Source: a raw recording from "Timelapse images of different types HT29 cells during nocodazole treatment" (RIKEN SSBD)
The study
The authors film cultured human HT29 colon carcinoma cells, which form apical cell-cell junctions poorly, while microtubules are depolymerised with nocodazole. The seven recordings are DIC movies and spinning-disc confocal movies of myosin light chain, F-actin (with or without alphaE-catenin siRNA) and a RhoA FRET biosensor.

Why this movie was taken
It is the nocodazole field of a day-long DIC pair; the other field is inferred to be the untreated control. The dose is inferred to be 10 µM, the paper's default. Greyscale is differential interference contrast with no label, so no specific protein or structure is marked, and bright or dark shading reflects optical gradients, not amount of material. Single panel, full field, 512 by 512 pixels; pixel size unknown, no scale bar or printed clock. There are 300 frames, 5 min apart by the archive's interval, from 0 to 24 h 55 min after the first frame. Drug addition time is not recorded; a jump in image and focus between frames 3 and 4 (10-15 min) is inferred to mark it, but the control field also jumps there. The authors' 8-bit export, contrast unchanged.

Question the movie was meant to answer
What, if anything, happens to the shape, arrangement and behaviour of HT29 cells over about a day with nocodazole, for comparison with the control field?

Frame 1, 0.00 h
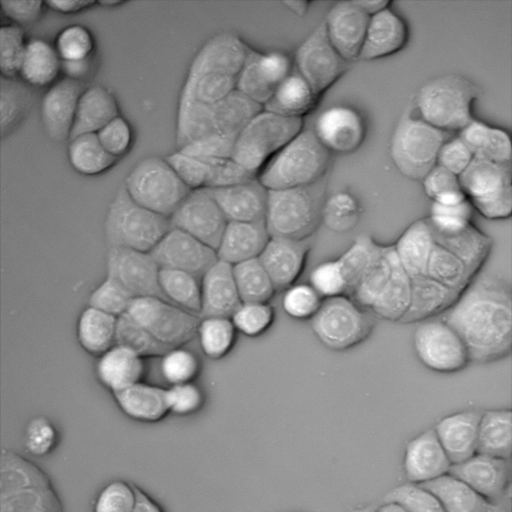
HT29 colon carcinoma cells grow here as islands of epithelium, in which each cell balances adhesion to its neighbours and to the substrate against tension in its actomyosin cortex. These cells are known to build apical junctions poorly, so they cohere without readily forming a tight, belted sheet. Microtubules normally carry cargo, help organise the cytoplasm and form the mitotic spindle. In other cells, nocodazole depolymerises them and releases GEF-H1, which activates RhoA and myosin; it also holds dividing cells in mitosis. The experiment therefore asks whether a day without microtubules makes the islands contract, tighten or reorganise, and what becomes of cells that try to divide.

The cells are probably still untreated, if the jump at 10-15 min marks drug addition. Most are in interphase: they lie flat and polygonal, with intact nuclei and distinct nucleoli, and meet along continuous borders. Adhesion is incomplete, as a cleft separates neighbours within the largest island, while some marginal cells spread thin skirts over free substrate. Rounded cells sit mainly on or beside the islands; some may be mitotic, others weakly attached or dying, and one still frame cannot separate these. A few isolated, coarsely granular ones are probably dying, so some death predates any drug effect.

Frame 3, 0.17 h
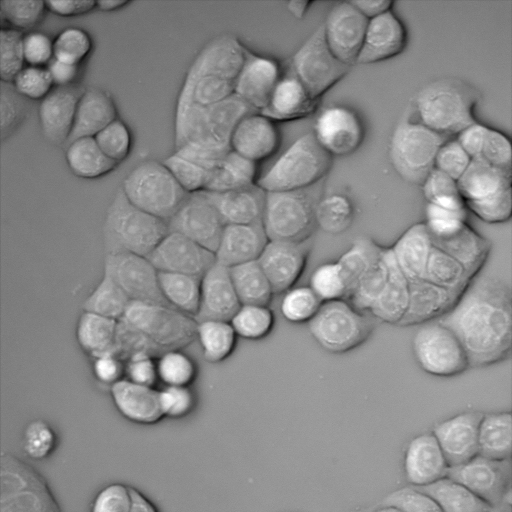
Cells are still able to divide, which fits the view that microtubules have not yet been lost. In the small cluster at the field's edge, a large rounded cell is replaced within 5 min by two similar round bodies, most likely daughters separating at the end of mitosis. This identifies one of the earlier ambiguous round cells as probably mitotic.

The large round cell below the main island also splits, into two small, irregular bodies with a transient spray of blebs. This could be cytokinesis with vigorous polar blebbing, where cortical tension pushes membrane outward, or apoptotic fragmentation; the small size of the pieces leaves it open.

Beside the cleft, an elongated cell pulls in its margins and becomes nearly spherical in 10 min, widening the gap to its neighbour. Mitotic rounding, driven by cortical actomyosin and loosened substrate adhesion, is likely, though simple retraction is possible. Most other island cells keep their borders and flat shape, so there is no island-wide contraction.

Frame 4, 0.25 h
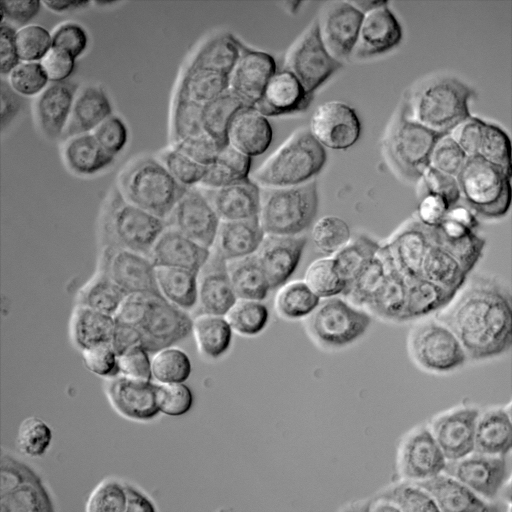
The islands show no clear contraction across the probable drug addition. Cells keep their neighbours, flat outlines and marginal skirts, and the new focal plane makes their intact nuclei and nucleoli easier to see. In other cells, nocodazole can strip dynamic microtubules within minutes, but any RhoA–myosin response here is too small or too early to detect. The refocus also prevents reading small changes in texture or height as biology.

The rounded cell beside the cleft stays spherical and shows no distinct nucleus, which strengthens the case for mitotic rounding. Below the main island, the two small bodies are now smooth, coherent cells without the spray of blebs, so cytokinesis looks more likely than apoptotic fragmentation.

Between the right-hand islands, a stack of refractile bodies has rearranged into one sphere and an adjacent pair. They are probably loosely attached, perhaps dying cells displaced by fluid exchange, although rapid division or fragmentation cannot be excluded.

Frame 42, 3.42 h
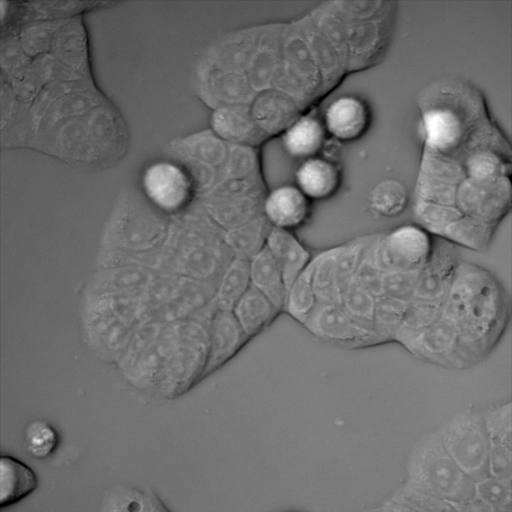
The islands are now compacting into smooth, cohesive sheets, the collective response missing at 0.25 h. Within 5-10 min of that frame the borders between cells fade, free margins bristle with small blebs, and one cell at the field's edge blebs violently before spreading again. By about 0.9 h marginal skirts and many clefts are gone, the cells' footprint is down by roughly a tenth, and most rounded marginal cells, including the refractile bodies between the right-hand islands, have flattened into the sheets, so those bodies were alive. Such blebbing points to a sudden rise in cortical contractility. In other cells microtubule loss releases GEF-H1 and activates RhoA (PMC7399486), so tension is probably carried across cadherin junctions here; neither is labelled.

Slower remodelling follows. The main island joins its lower right neighbour, while the two right-hand islands, bridged at first, part between about 2.8 and 3.1 h. At 3.25-3.42 h cells in the neck below the main island's upper lobe round up, leaving only a narrow link. Straight and concave margins suggest contractile cables or stretched edges, and contacts lacking enough adhesion probably give way.

Several spheres beside the main island persist for over 2.5 h without visible cytokinesis, and new ones appear on islands from about 2.3 h. This fits mitotic arrest without spindles, although the formerly vacuolated sphere may be something else.

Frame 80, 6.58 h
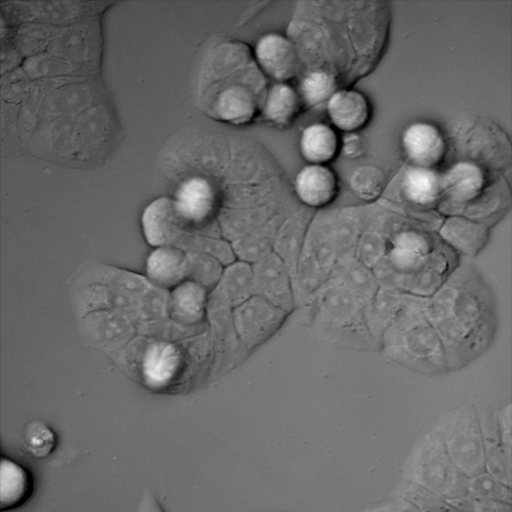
Cells keep rounding up and staying round, roughly doubling the number of spheres, as expected if cells keep entering mitosis but cannot leave it. The pair of spheres between the islands and the one on the main island persist for over three hours without visible cleavage or flattening. Without microtubules, unattached kinetochores probably keep the spindle checkpoint on; chromosomes are not resolved, so some non-mitotic rounding remains possible. The second large sphere on the right-hand island is not a daughter: the flat cell above the first sphere contracts into it between about 5.1 and 5.25 h, and the first keeps its size.

Rounding now also breaks the sheets. In the main island, central cells begin to round around 5.1 h, a cleft runs in from the free margin by 6.1 h, and it is a wide gap by 6.6 h. Rounding cells probably give up substrate grip and some junctional area, so tension pulls their neighbours apart. The upper island, tied to the main one by a neck of rounding and strongly blebbing cells, comes away by about 5.5 h and then splits at about 6.25 h.

Adhesion still rebuilds elsewhere: the two right-hand islands rejoin by about 4.5 h, so their earlier parting was temporary, and the lower one broadens its junction with the main island.

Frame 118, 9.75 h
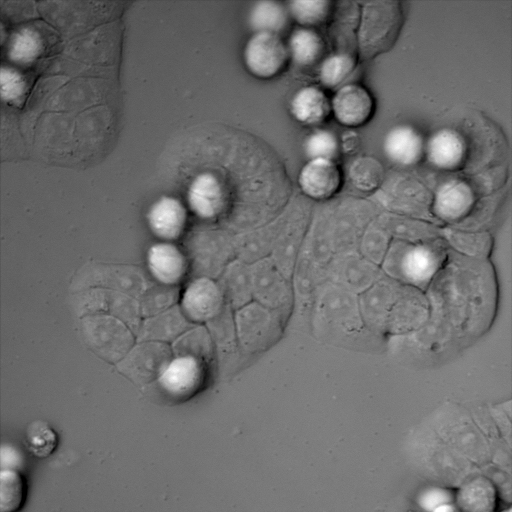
Entry into mitotic-like rounding continues with no visible exit, so the sheets keep losing flat cells: spheres rise from about 17 to about 25, including new ones on the upper-left and lower-right islands from roughly 8.7 h. The pair between the islands has now stayed round for over six hours without cleaving or respreading, strengthening the case for checkpoint arrest.

The upper island shows the cost most clearly. Its smaller fragment loses its last flat cells, mainly between 8.7 and 9.25 h, and becomes part of a cluster of spheres drawn toward the surviving flat lobe. The spheres still cling together, so some cell–cell adhesion probably outlasts substrate spreading. One sphere shifts off the right-hand sheet, and one of the pair rides up over the other, as expected of weakly anchored cells.

The main island tears no further. Its partly rounded central cells finish rounding by about 7 h, yet flat neighbours stay joined around them with sharp borders. Rounding therefore does not inevitably spread a rupture; the earlier cleft may partly be space those cells vacated.

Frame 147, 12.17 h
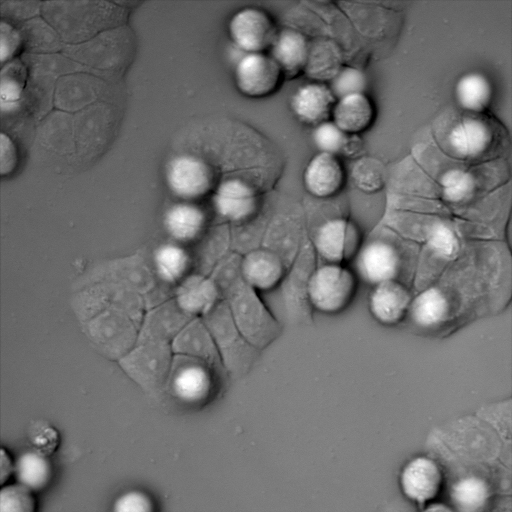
Clustered rounding now pulls a sheet apart, extending the rupture mechanism proposed at 6.58 h. In the right-hand sheet, flat cells near its join with the main island contract into compact shapes by about 10.2 h and begin rounding by 10.6 h. A gap opens beside them by 11.0 h, and more cells round by 11.75 h. Clustered losses of spread area probably leave too few flat contacts to carry the tension. The surviving sheet draws back behind a concave margin, its cells narrowed into strips, although touching spheres still span part of the break. The main island loses flat cells too: one in its upper lobe draws in from about 10 h, notching the margin, and is spherical by about 11.3 h; another, on the edge facing the break, rounds by 11.75 h, and a slit opens beside it.

Spheres rise from about 25 to 35, some drifting into the field, and none clearly respreads or divides, so prolonged arrest remains likely. One in the chain, already rough at 9.75 h, stays covered in blebs to 12.17 h without bursting or shrinking; this suggests sustained cortical tension in a living cell, although early apoptosis remains possible.

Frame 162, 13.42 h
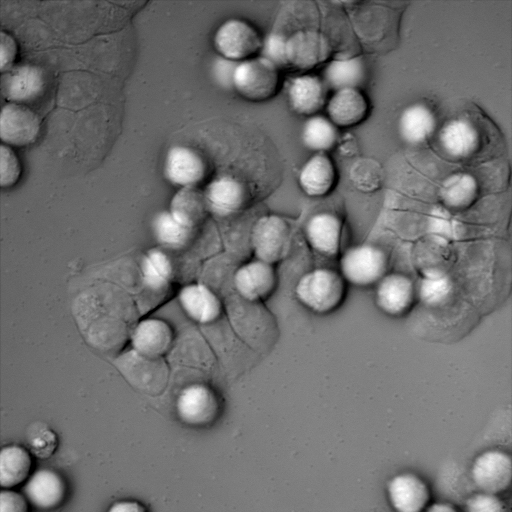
Mitotic-like rounding now breaks the main island in its interior. Its outer lobe is intact at 12.59 h, but by 12.84 h one flat cell has become a sphere, and clefts have opened beside it, separating that lobe from the centre. The neighbouring half-rounded cell finishes rounding at about the same time. Cortical contraction and loss of substrate grip within about 15 min probably pull away faster than neighbours can spread to compensate. The cleft edges are straight, as expected under tension, yet the gap widens little afterwards, probably because the sphere still holds adjacent cells. The slit noted at 12.17 h closes rather than spreading, so it did not start this rupture.

Rounding also consumes most visible flat cells of the lower-right island, starting by 12.33 h, and adds cells in the right-hand sheet. Spheres rise from about 35 to 40 without clear division or respreading, still consistent with arrest. One sphere crosses onto the right-hand sheet's edge, evidence of weak anchorage.

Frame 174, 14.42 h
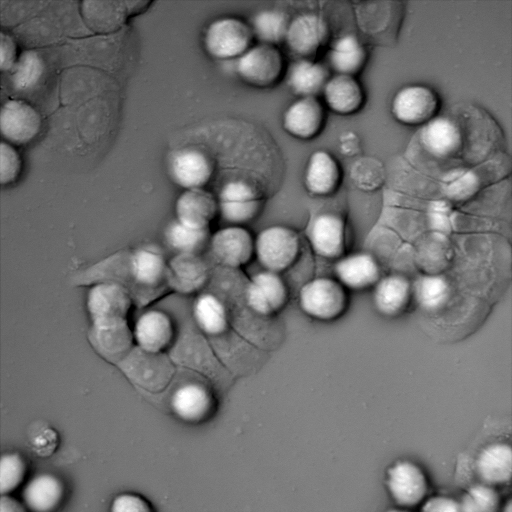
Rounding now reaches the main island's core and margin, and the sheet splits into smaller patches. Just below the upper lobe, a flat central cell begins to contract by about 13.75 h and is spherical by 14.1 h, while its half-rounded neighbour finishes by about 14.25 h. A gap opens where they had spread, leaving the upper lobe joined to the rest mainly through clustered spheres.

The outer lobe, stable since the 12.84 h cleft, contracts abruptly between 13.92 and 14.09 h. Two adjoining bodies thicken together and stay pressed against each other, while the cell above is left as a tapered spike. Such synchrony suggests recoil after substrate grip fails, although paired mitotic entry, or one cell with two nuclei, is possible.

Spheres rise to roughly 45, none clearly dividing or respreading, so arrest remains likely. One in the upper cluster blebs strongly around 14 h but stays whole. The sphere that had reached the right-hand sheet's edge moves off again, confirming weak anchorage.

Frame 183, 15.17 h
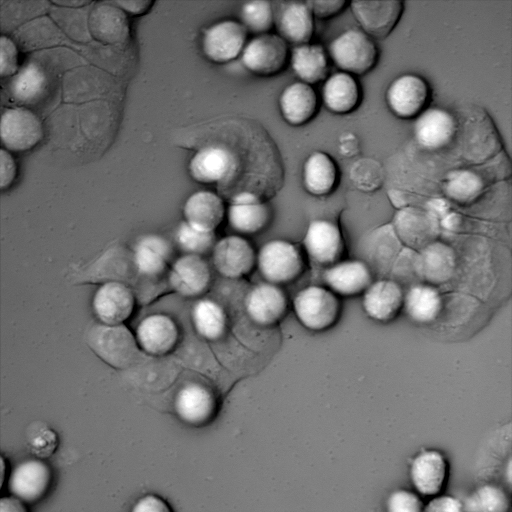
Rounding continues to take single flat cells out of the sheets, and the remaining cells do not spread to replace them. In the right-hand sheet, a flat cell on the concave margin stays joined to its neighbours at 14.67 h but is a compact dome by 14.84 h, leaving a notch above it. It still touches adjacent cells, so cell–cell adhesion probably again outlasts substrate spreading. Flat material among the spheres at the old join withdraws at about the same time, leaving thin tethers, and cells in the cluster at the field's edge also thicken and round.

The outer lobe's pair diverges: the upper body becomes a sphere by about 15.0 h, while the lower stays attached as a smooth, elongated mound. This makes two cells likelier than one binucleate cell and weakens paired mitotic entry; the lower may simply have been compressed or recoiled. The upper-left sheet remains cohesive. I see no clear division or respreading, which remains consistent with prolonged arrest.

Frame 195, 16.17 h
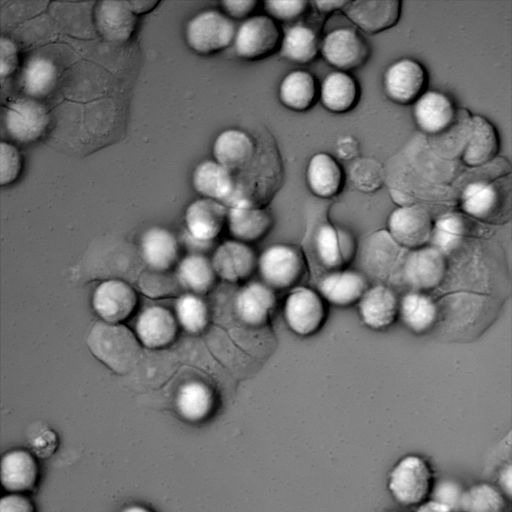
Rounding now takes spread area from two more patches. In the main island's upper lobe, the cell with the leftward skirt pulls it in between about 15.67 and 15.84 h, and a new sphere emerges on top. The bright sphere already there becomes a multi-lobed group from 15.34 h, too overlapped to tell cleavage from blebbing or hidden cells rising into view. In the right-hand sheet, flat cells on the upper margin stay spread until about 15.84 h, then contract into adjoining domes by 16.17 h. They remain pressed together, so adhesion again probably outlasts substrate grip.

Spreading is not entirely lost, which tempers my 15.17 h statement: the tapered cell at the main island's outer edge broadens into a thin skirt. At the break between sheets, thin material also broadens around one rounded cell. That could be the first partial respreading, as in mitotic slippage, or a flat neighbour beneath it. Elsewhere most spheres persist, consistent with arrest, and the upper-left sheet stays cohesive.

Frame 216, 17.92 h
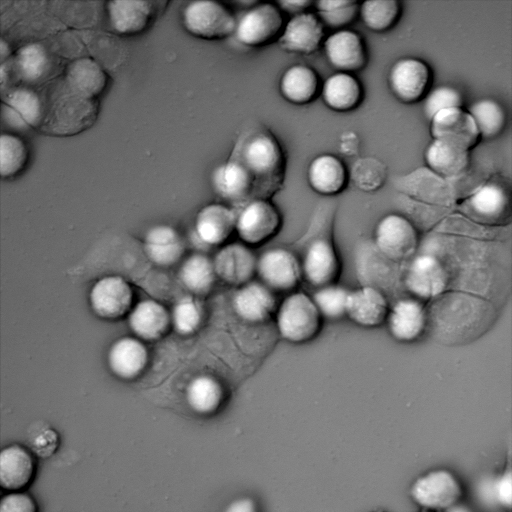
Rounding reaches the upper-left sheet, the last large patch without much loss. One flat cell on its free side becomes a sphere between about 17.34 and 17.92 h, and the lower neighbours draw into a shorter, thicker lobe without detaching. In the right-hand sheet, the domes on the upper margin become spheres by about 16.5 h, and another flat cell rounds beneath them by 17.34 h. The remaining cells narrow into strips behind concave edges, as expected if fewer substrate attachments carry the tension.

The main island's elongated mound stays attached until 17.34 h, then is spherical by 17.67 h, over 2.5 h after its partner. That supports two separate cells with their own timing, rather than shared recoil alone.

At the break between sheets, the rounded cell now grades smoothly into its thin fan, making a teardrop. This favours one cell over a hidden neighbour, but retained attachment fits as well as respreading. Dark lines across some spheres do not progress to separation, so I see no clear division.

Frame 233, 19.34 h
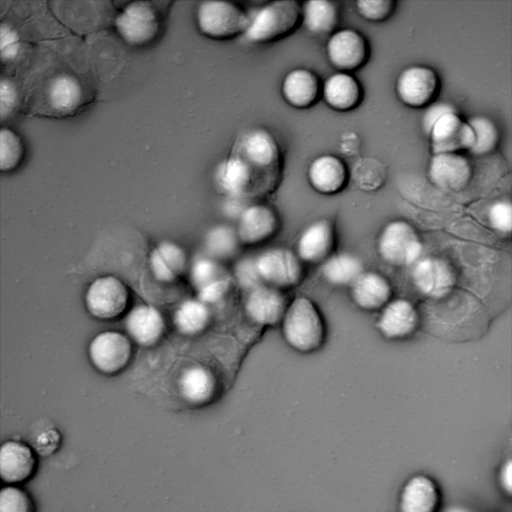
The spheres now rearrange more than new ones form: substrate grip is probably so weak that remaining cell–cell contacts and tension can pull rounded cells together. In the main island, the left sphere of the pair beneath the upper lobe moves toward the centre between about 18.17 and 18.67 h. Central spheres crowd and partly overlap there, and their blur suggests that some have risen above the focal plane. The sheet beneath stays flat, but its lower margin turns concave and sharp by 19.34 h, as expected of an edge under greater tension.

The teardrop cell at the break withdraws its fan from about 18.4 h, leaving little more than a thin spike. This favours retained attachment over respreading from mitotic slippage. The main island's outer skirt persists, however, so some spreading remains possible.

The upper-left lobe shortens further, yet its flat cells stay joined along clear borders. No clear division is visible, so prolonged arrest remains likely.

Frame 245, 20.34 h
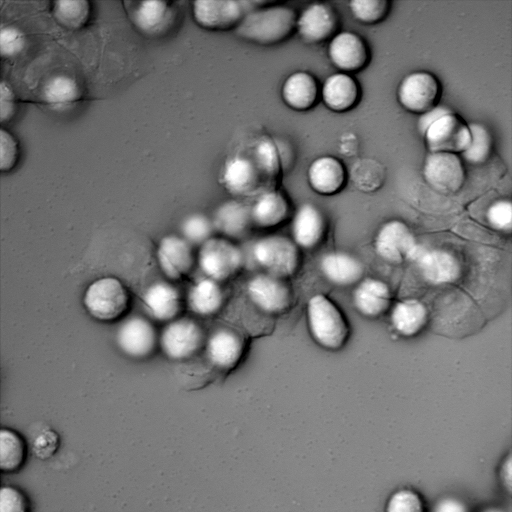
Rounding and recoil now dismantle most of the main island's remaining lower sheet. One flat cell on its outer side stays spread until 19.5 h, thickens behind a sharp edge by 19.67 h, and is a sphere by 19.84 h. The sphere riding on the sheet is then carried toward the centre and its neighbour is displaced inward, while the concave margin shortens. By 20.34 h a frayed skirt and a small central patch remain. Losing that cell's substrate grip probably let residual actomyosin tension pull the sheet in, with rounded cells still attached.

The upper-left lobe loses another flat cell, which rounds by about 20.0 h. Yet its free side broadens into a thin skirt above a straight, taut-looking lower edge. Some protrusion therefore persists, tempering the picture of steady shortening.

A blurred sphere emerges above the central cluster from about 19.84 h. It was probably squeezed upward or out of the pile; overlap hides its origin, so I cannot call it a division.

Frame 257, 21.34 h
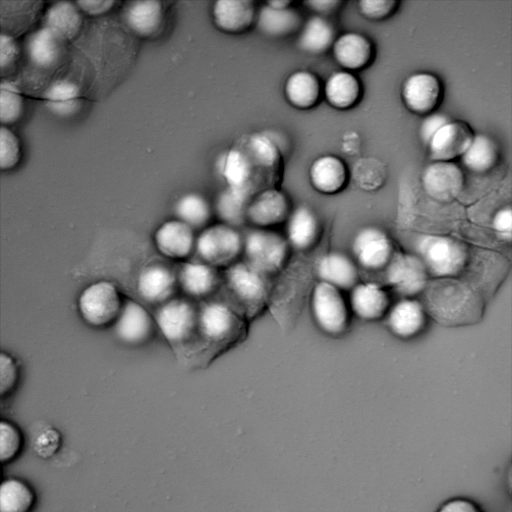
The remaining flat cells still protrude, even as rounded cells dominate the islands, so loss of spreading is not one-way. In the main island, the frayed lower skirt smooths into a broader, pointed lamella by 21.34 h, and a thin triangular one extends beside it from about 21.17 h. The right-hand sheet likewise gains a clearer skirt on its inner side around 21 h. Actin-driven protrusion probably continues without microtubules; these are flat cells spreading, not spheres visibly respreading, so they are not evidence of mitotic slippage.

Tension still reshapes the sheets. The right-hand sheet's lower lobe becomes angular and thicker-edged, with its nucleus and nucleolus distinct, consistent with interphase. The upper-left lobe's free skirt draws back, reversing some of its recent broadening.

At the break, a rounded cell shifts away from the right-hand sheet by about 20.67 h, exposing a duller body between it and its former neighbour. Uncovering or rounding of a hidden cell is likelier than division, but overlap leaves this unresolved.

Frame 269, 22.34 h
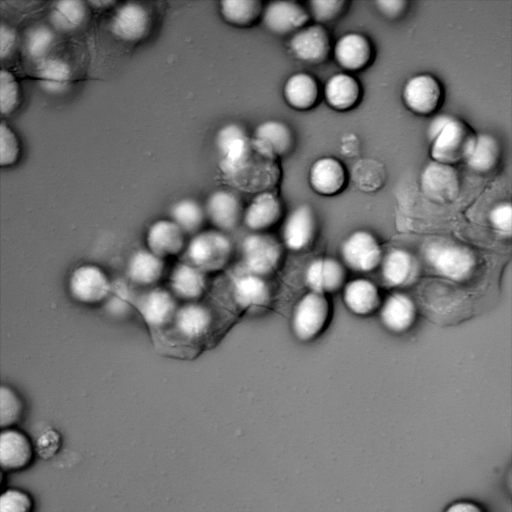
Contraction regains the upper hand, reversing much of the spreading noted at 21.34 h. In the main island, the body near the inner margin bulges by 21.50 h and is a compact sphere by 21.67 h; the pointed lamella beside it then shortens to a concave edge. The outer skirt largely disappears after about 22.0 h, and the upper-left lobe's flat side narrows late in the hour. Remaining protrusions probably lose to cortical tension as substrate grip fails.

Adhesions still transmit force: two rounded cells at the break are drawn into a narrow contact from about 21.42 h that still holds at 22.34 h, while the lower, egg-shaped one edges toward the main island. The duller body beside them becomes a distinct sphere by 22.0 h, favouring rounding over division there.

The upper lobe's two spheres separate above a body that turns granular, with a ragged edge. Spread material has stayed visible beneath these spheres since the lobe contracted, so this is most likely the lobe's remaining flat cell being uncovered and pulling in, with retraction fibres; early death remains possible. A cell in the upper chain turns irregular and then rough-surfaced, suggesting blebbing; no division is clear.

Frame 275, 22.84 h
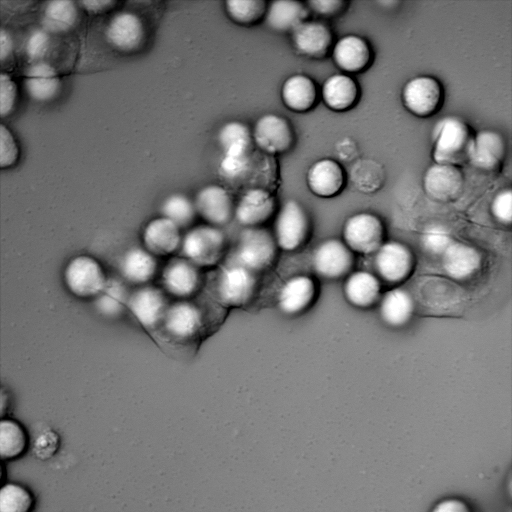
Contraction continues to shrink the remaining spread area. In the main island, the broad lower skirt narrows to a V between concave edges by about 22.67 h, and the right-hand sheet's lower lobe exchanges its angular border for a straight, probably taut lower edge. Its oval nucleus and nucleolus remain intact, so this cell is still in interphase and retracting without mitotic entry. The blurred inner skirt of that sheet is harder to judge because focus also changes.

At the break, the narrow contact between two rounded cells gives way around 22.50 h. The freed egg-shaped cell shortens, turns and is drawn toward the main island, while its neighbour becomes a clean sphere. A remaining attachment to the island probably pulls it.

The rough-surfaced cell in the upper chain keeps blebbing but regains a rounder outline and stays whole, favouring active cortical contraction over death. The upper lobe's granular body also stays coherent, with short fibres on its flank, so retraction fibres are likely, though its fate is unresolved. No clear division occurs.

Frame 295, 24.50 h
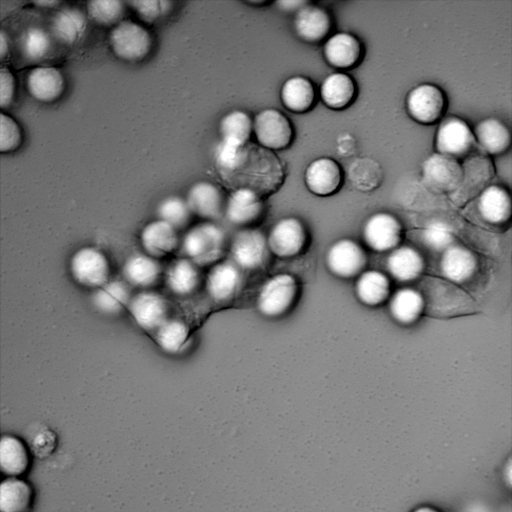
Tension now breaks the last visible link between the main island and the rounded cells at the break. The cell that was a teardrop with a fan at 17.92 h, now on the main island's side, becomes nearly spherical by about 24.25 h, and the freed egg-shaped cell below it edges inward. Between 24.25 and 24.50 h, the five-sphere cluster shifts as a unit toward the right-hand sheet, opening a clear gap. Its cells stay together, so their mutual adhesion, and probably their attachment to that sheet, outlasts the weaker bridge; this supports recoil over independent drift.

The main island's lower skirt shortens from about 23.4 h, and a sphere ends up at its tip, as if drawn down with the retracting edge. The upper-left lobe loses its straight flat margin, mainly after 23.67 h.

The upper lobe's granular body becomes more exposed, broad and wrinkled, with a ragged rim, as the spheres slide off it. A flat cell uncovered and spreading again would look like this, and its coarse, low-contrast texture also fits a swelling, dying cell; since spread material lay there before, mitotic slippage is not needed to explain it. No clear division occurs.

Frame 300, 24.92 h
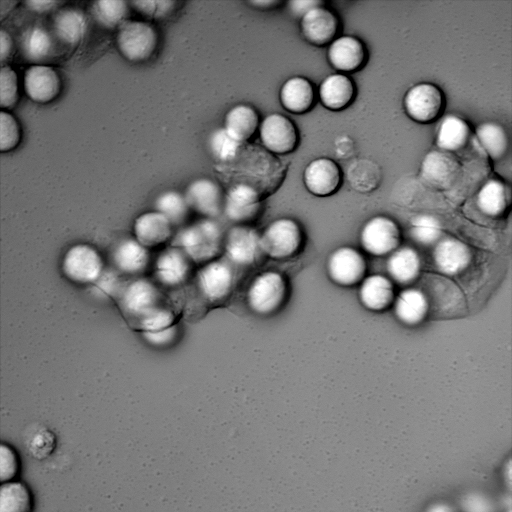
Some flat cells still protrude at the end of the recording, so adhesion and contractility have not eliminated spreading. Beside the right-hand sheet's lower lobe, a smooth, thin lamella becomes distinct on the outer side by 24.84 h, while the lobe itself exchanges its drawn-out tip for a rounded border. A faint skirt also broadens at the main island's inner margin. Actin-driven protrusion probably continues without microtubules, although slight refocusing may exaggerate how suddenly these edges appear.

At the main island's lower tip, the pointed skirt blunts into a short, taut edge lying across its sphere, which slips partly beyond it by 24.92 h. The edge probably recoiled past a weakly anchored cell.

The upper lobe's granular body stays broad, shows an oval, nucleus-like outline and gains a small spike. This modestly favours a living, partly spread interphase cell over a dying one, and fits a flat cell that never rounded. No sphere clearly divides; one between the islands has stayed round and whole since about 0.67 h, over 24 h, consistent with prolonged mitotic arrest. Without chromosome labelling, arrest remains an inference.

